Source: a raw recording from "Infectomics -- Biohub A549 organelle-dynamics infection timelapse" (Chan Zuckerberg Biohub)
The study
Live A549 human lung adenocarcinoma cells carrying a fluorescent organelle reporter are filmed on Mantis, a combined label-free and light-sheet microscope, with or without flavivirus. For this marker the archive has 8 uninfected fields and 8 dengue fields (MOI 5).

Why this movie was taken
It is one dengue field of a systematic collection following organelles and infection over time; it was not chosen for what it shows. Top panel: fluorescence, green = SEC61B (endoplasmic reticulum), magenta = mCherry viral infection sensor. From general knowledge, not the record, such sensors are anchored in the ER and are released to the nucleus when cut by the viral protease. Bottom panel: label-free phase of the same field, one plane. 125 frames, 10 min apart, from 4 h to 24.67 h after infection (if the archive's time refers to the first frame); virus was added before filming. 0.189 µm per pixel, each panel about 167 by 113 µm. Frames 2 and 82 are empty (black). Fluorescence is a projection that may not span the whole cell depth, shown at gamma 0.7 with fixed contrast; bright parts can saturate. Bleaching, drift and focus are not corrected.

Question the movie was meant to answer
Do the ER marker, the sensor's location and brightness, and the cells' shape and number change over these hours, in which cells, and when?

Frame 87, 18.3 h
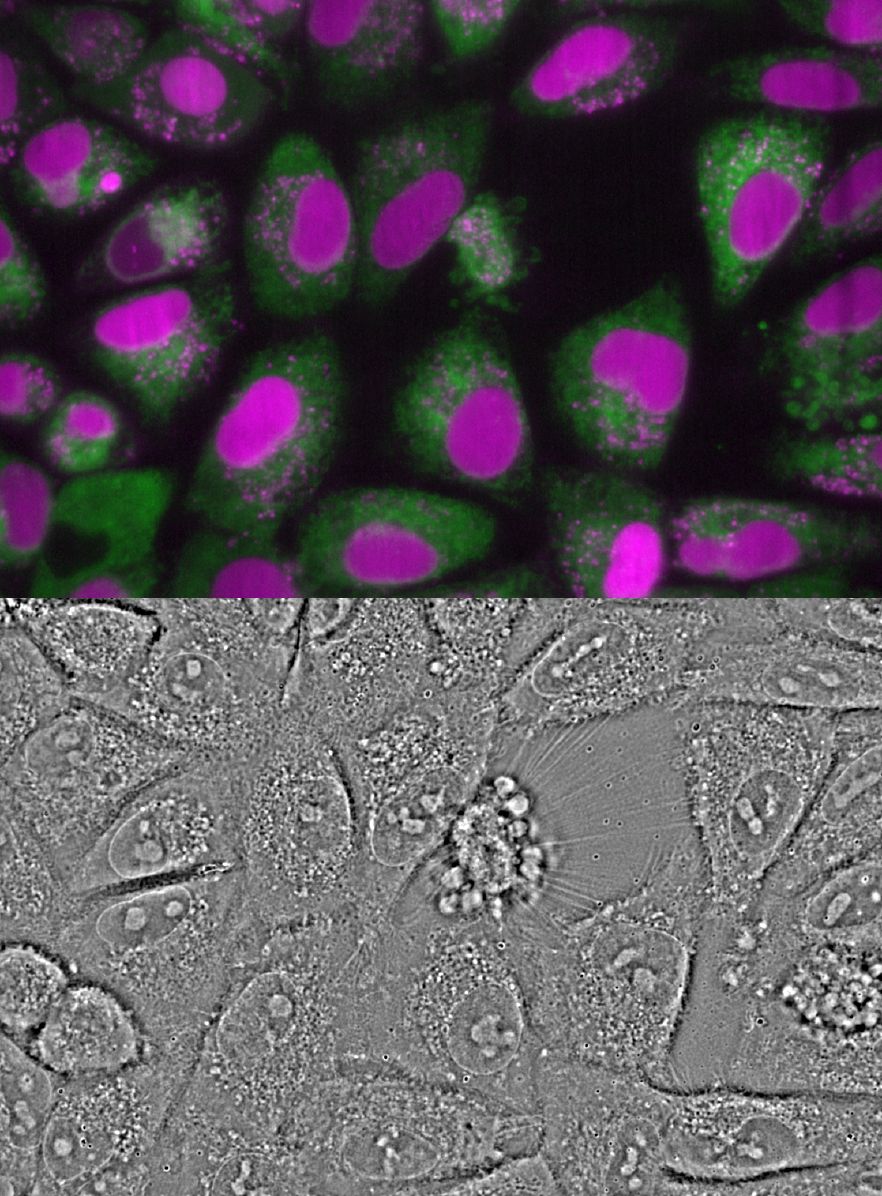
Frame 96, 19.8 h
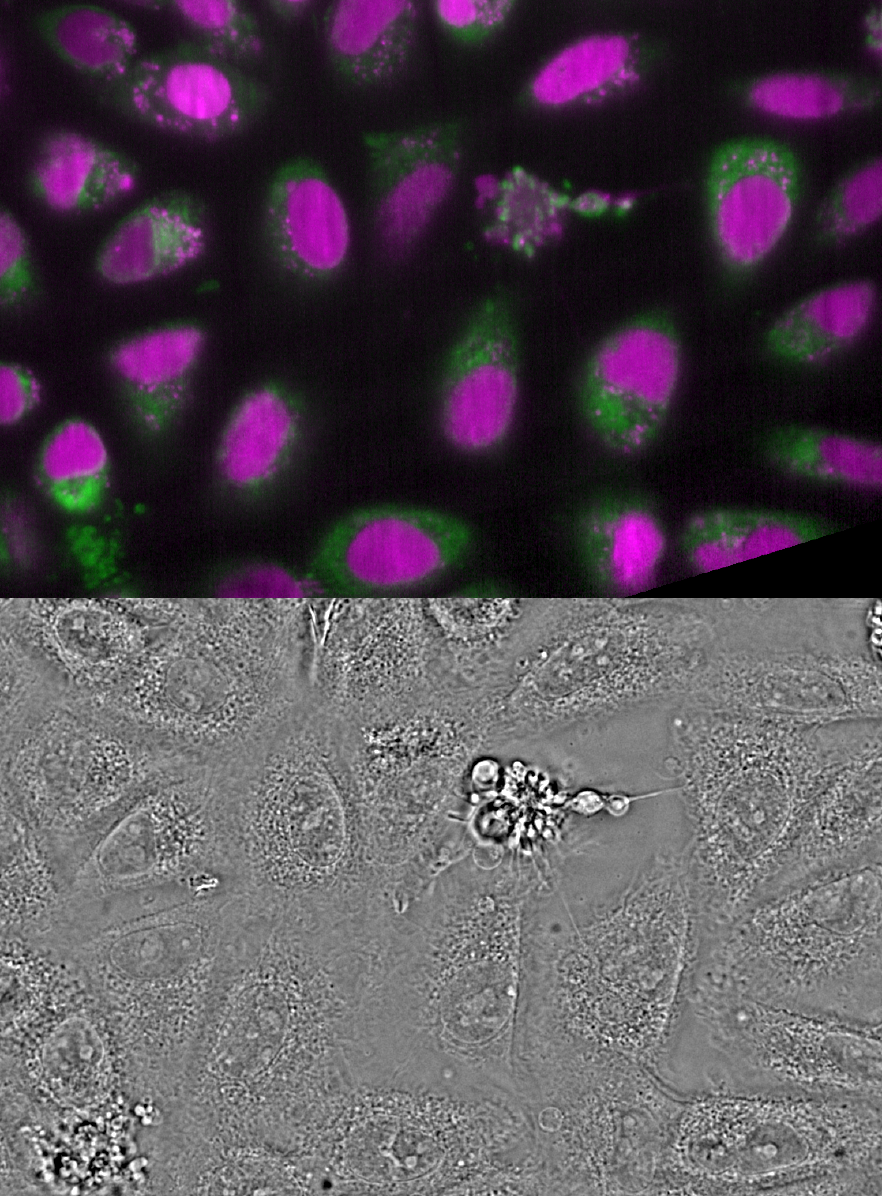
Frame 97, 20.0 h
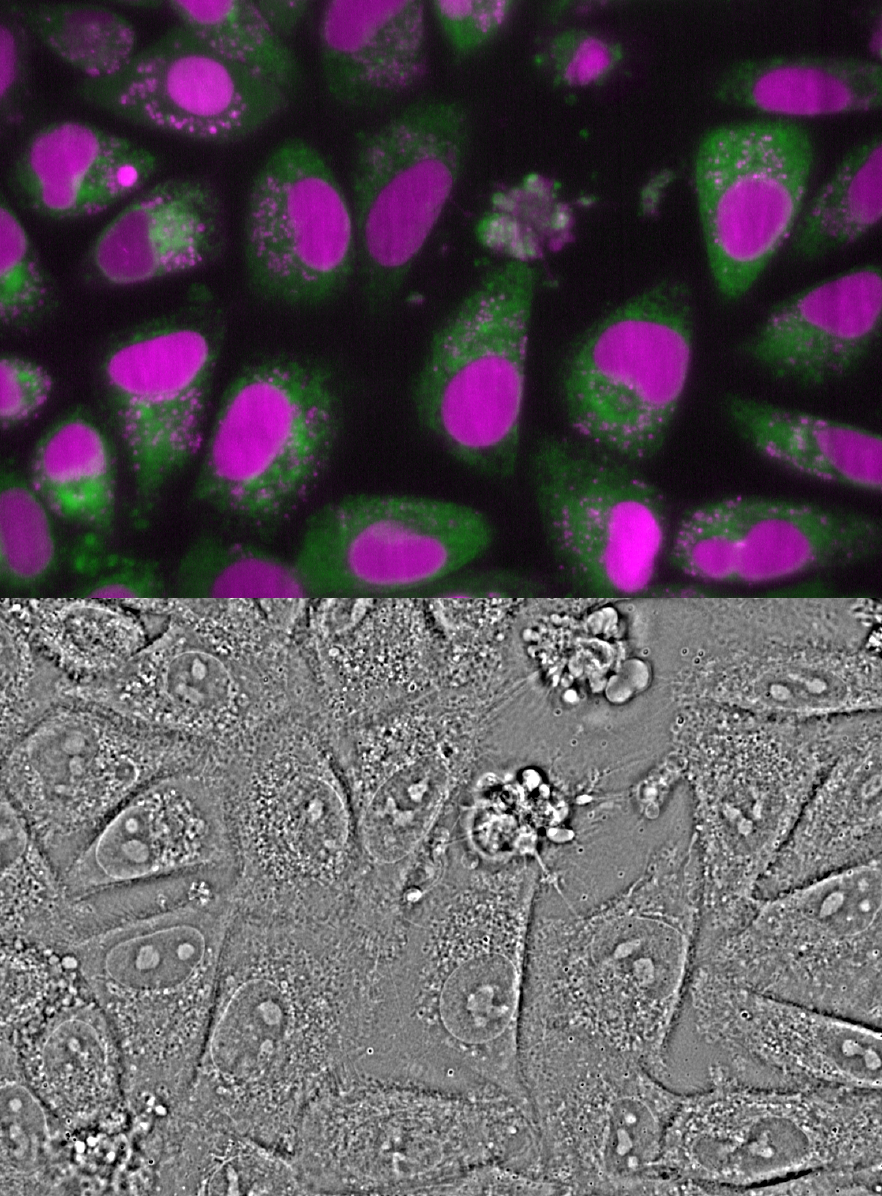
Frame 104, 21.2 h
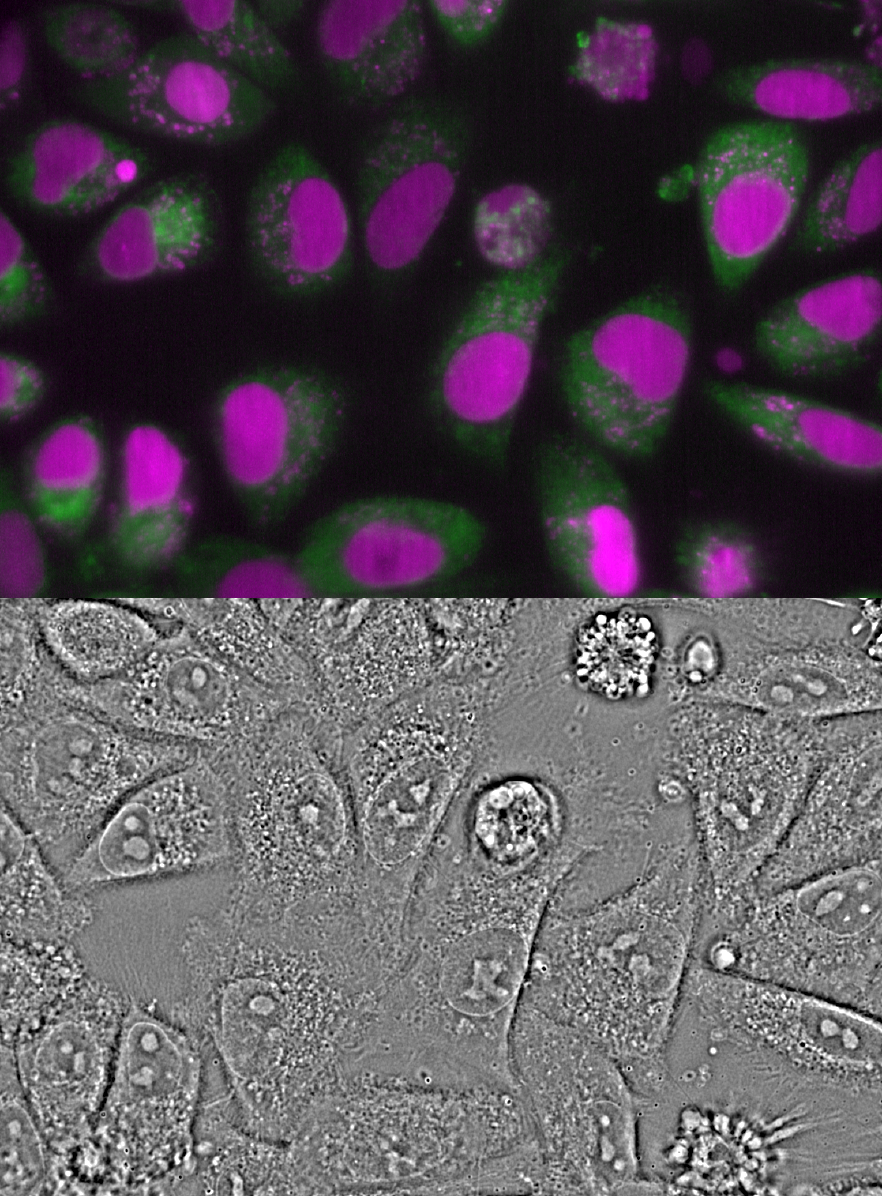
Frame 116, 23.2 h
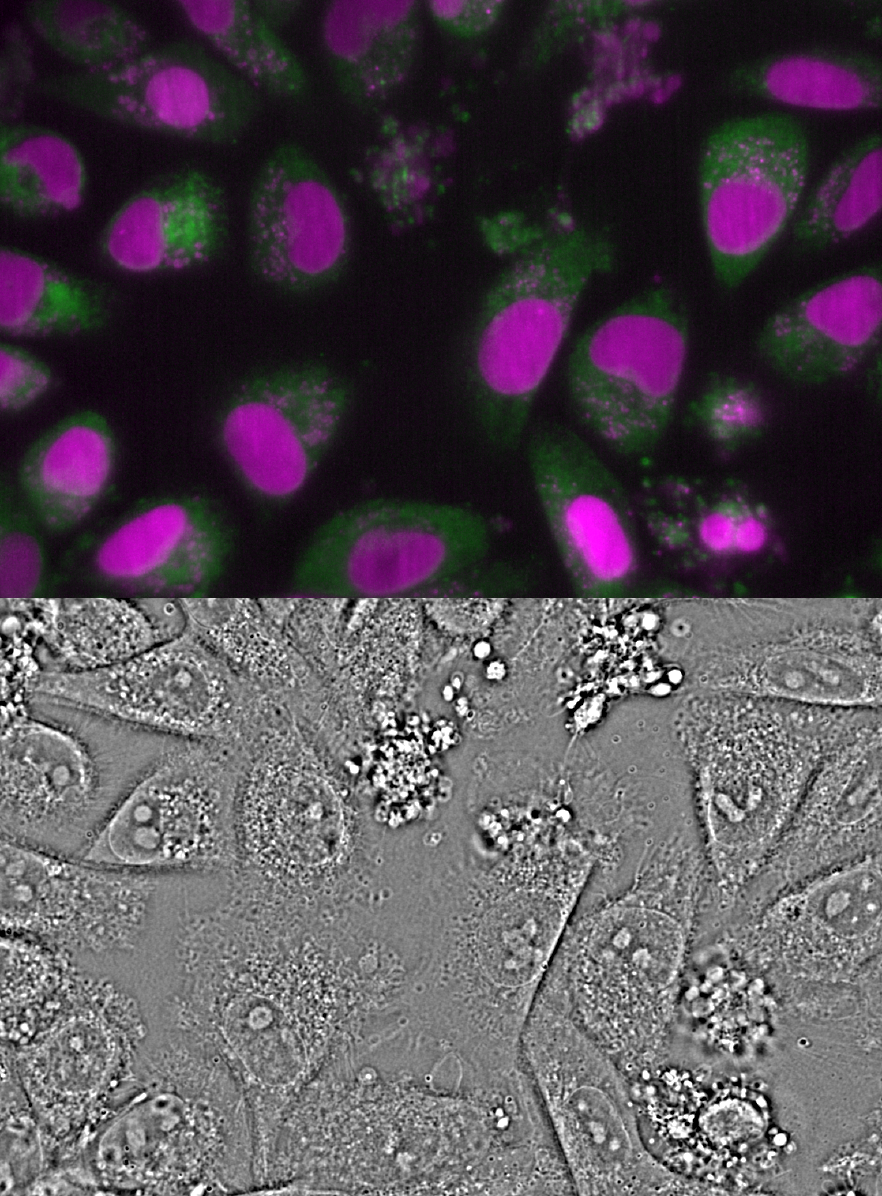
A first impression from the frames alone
Death follows time since sensor release better than sensor brightness. In the notes' count, seven of eight tracked cells filled by about 10 h die, against three of seven filled later. The bottom-right nucleus is the brightest from about 14.3 h onward yet survives, while the dim bottom-centre cell dies. This suggests an infection clock, or accumulated stress, sets death rather than the amount of protease signal. Brightness also depends on sensor expression, so it is a poor measure of viral load. Exceptions exist (a cell filled around 14 h is dead by 21.2 h) and numbers are small.

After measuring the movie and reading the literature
Early dengue signal only weakly predicts death
In two views of dengue-infected lung cells from one well, cells whose infection sensor switched on early died somewhat more often within a day (10 of 16 against 8 of 22), but this could be chance and switch-on time was not shown to predict death better than sensor brightness.

The claim that death follows time since sensor release better than sensor brightness is not established. The direct comparison spans zero, and no independent well carries a usable sensor.

Dengue-infected A549 cells here fill their nuclei with the mCherry sensor mostly between 8 and 14 h, and in the main movie bleb and detach from about 18 h. I tracked 42 sensor-positive cells in this movie and in the only other field with a usable sensor, from the same well. Of 38 with a release time, 18 were scored dead.

The anecdotes are real. A very bright nucleus survives and a dimmer cell dies. But the bright survivor entered already filled, so it cannot set timing against brightness. The reader's count does not hold: 6 of 9 cells filled by 10 h die against 4 of 11 later, and 10/16 against 8/22 pooled (p=0.19). Brightness splits the cells similarly, 12/21 against 6/21 (p=0.12). Reading stills probably missed early-filled edge cells.

With survivors censored, release ranks deaths at concordance 0.66 (p=0.03) and brightness at 0.63 (p=0.08) in the same 38 cells; the difference runs from -0.17 to +0.23. Treating both late-dividing cells alike, dropping insecure tracks or dropping dividing lineages takes release to 0.58-0.65 with p from 0.06 to 0.34.

Some measurements lean the other way. The joint Cox fit favours release (0.68±0.40 against 0.30±0.30), and time since release fits deaths slightly better than time since infection (log-likelihood +0.9 to +2.3). Among dying cells release does not order death (Spearman 0.20; lag 11.4±2.8 h), but simulation shows this excludes only a tight clock, with spread below about 1 h; a clock with a spread of 1.5-3.5 h would often look the same. So a loose timing effect stays open.

The likeliest account is ordinary: cells in which infection advances earlier have longer to die before filming ends, and brightness is another noisy readout of the same progress. That is inference; cause, viral load and death pathway are untested. The uninfected field viewed has one clear death and no release, so infection plausibly drives most deaths, but the sensor-less dengue field also shows few.

Projection, bleaching and cell thickness could blur brightness more than timing and favour release. The record has no paper. The nearest opened paper times a similar sensor per cell in dengue (PMC9640912); poliovirus work measures midpoint, maximum and lysis per cell (PMC8100109). What is left as new is a weak, unreplicated association.

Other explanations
1. A loose infection clock or accumulated stress that outpredicts brightness. For: Cox and likelihood leans above; simulated clocks of SD 1.5-3.5 h are compatible with the low Spearman. The eight released survivors at 14-16 h do not refute it, since the fitted median lag is about 14-15 h. Against: difference from brightness spans zero; the effect weakens without dividers or insecure tracks. About 20%. A tight clock (SD under about 1 h) is unlikely.

2. Cell state or an independent trigger as main cause. For: green ER intensity had the highest main-field concordance, 0.77 (p=0.006, uncorrected); dropping dividers weakens the release effect; a sensor-negative cell also dies (frame 93). Against: ER concordance is 0.45 in the other field. About 15%.

3. Imaging stress as main cause. For: one uninfected cell clearly dies (about frame 95) and the sensor-less dengue B2 field shows only a few deaths, so well effects are possible. Against: 18 scored deaths in two C2 fields against one clear death in the uninfected field. About 5%.

Immortal-time bias contributes little: all but two timed cells released before the first death at frame 70. Dropping those two cells from the 35 fully traced lowers release C from 0.67 to 0.64.

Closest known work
Nearest opened: PMC9640912 (selected passages): dengue-infected U2OS with an ER-anchored, protease-released nuclear reporter; per-cell half-maximum about 14 h. Same kind of sensor and timing measure; the passages returned contain no death analysis.

PMC8100109 (opened, selected passages): single-cell poliovirus GFP with midpoint, maximum and lysis time fitted per cell; their relations are in supplementary Fig. S1 per the text, which I could not see. Same variables, different virus.

PMC11598947 (opened, selected passages): poliovirus donor cells with lytic spread established infection earlier than non-lytic ones; concerns spread mode, not survival.

PMC12336820 (opened, selected passages): reporter cleavage kinetics in dengue; no death link in passages read.

PMC10901367 (not opened, abstract only): heterogeneous single-cell HSV-1 kinetics.

Left as new: only a weak, unreplicated link between sensor release and death in dengue-infected A549.

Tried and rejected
My first draft read the wide lag spread and the eight long survivors as evidence against any clock. Simulation shows they exclude only a tight one; that argument was withdrawn.

Scoring inconsistency found: main 19 was counted dead through a daughter while other-field 18, which also lost a daughter, was not. Treating them alike gives C 0.64 (p=0.07) or 0.65 (p=0.06).

Whole-field high-contrast phase area failed as a death measure: it rises as much in the uninfected field.

Fixed-threshold release (250 units) gave C 0.58-0.65. Brightness normalised to early cytoplasmic sensor gave 0.52-0.60, no better than raw brightness. Later brightness (frames 71-81) gave 0.66 (p=0.045, n=41), equal to release.

Jitter of ±4 frames kept release C at 0.61-0.69 and brightness C at 0.61-0.64.

Weak points: main 13 drifted off its nucleus (release judged by eye); main 15 track lost after about frame 100; edge cells less secure; four cells have no release time; at least one sensor-positive cell at the right edge (dead about frame 116) was not tracked. No multiple-test correction.

Projection and excerpting: stills probably led the reader to miss edge cells. A projection not spanning the cell, bleaching, focus and cell thickness can blur brightness ranks more than half-maximum times, so they could create part of any apparent advantage of release. Saturation is at most about 0.2% of pixels at the late frames checked.

Not run: caspase or viral-load readout, full survival analysis in all eight dengue fields (not available here).

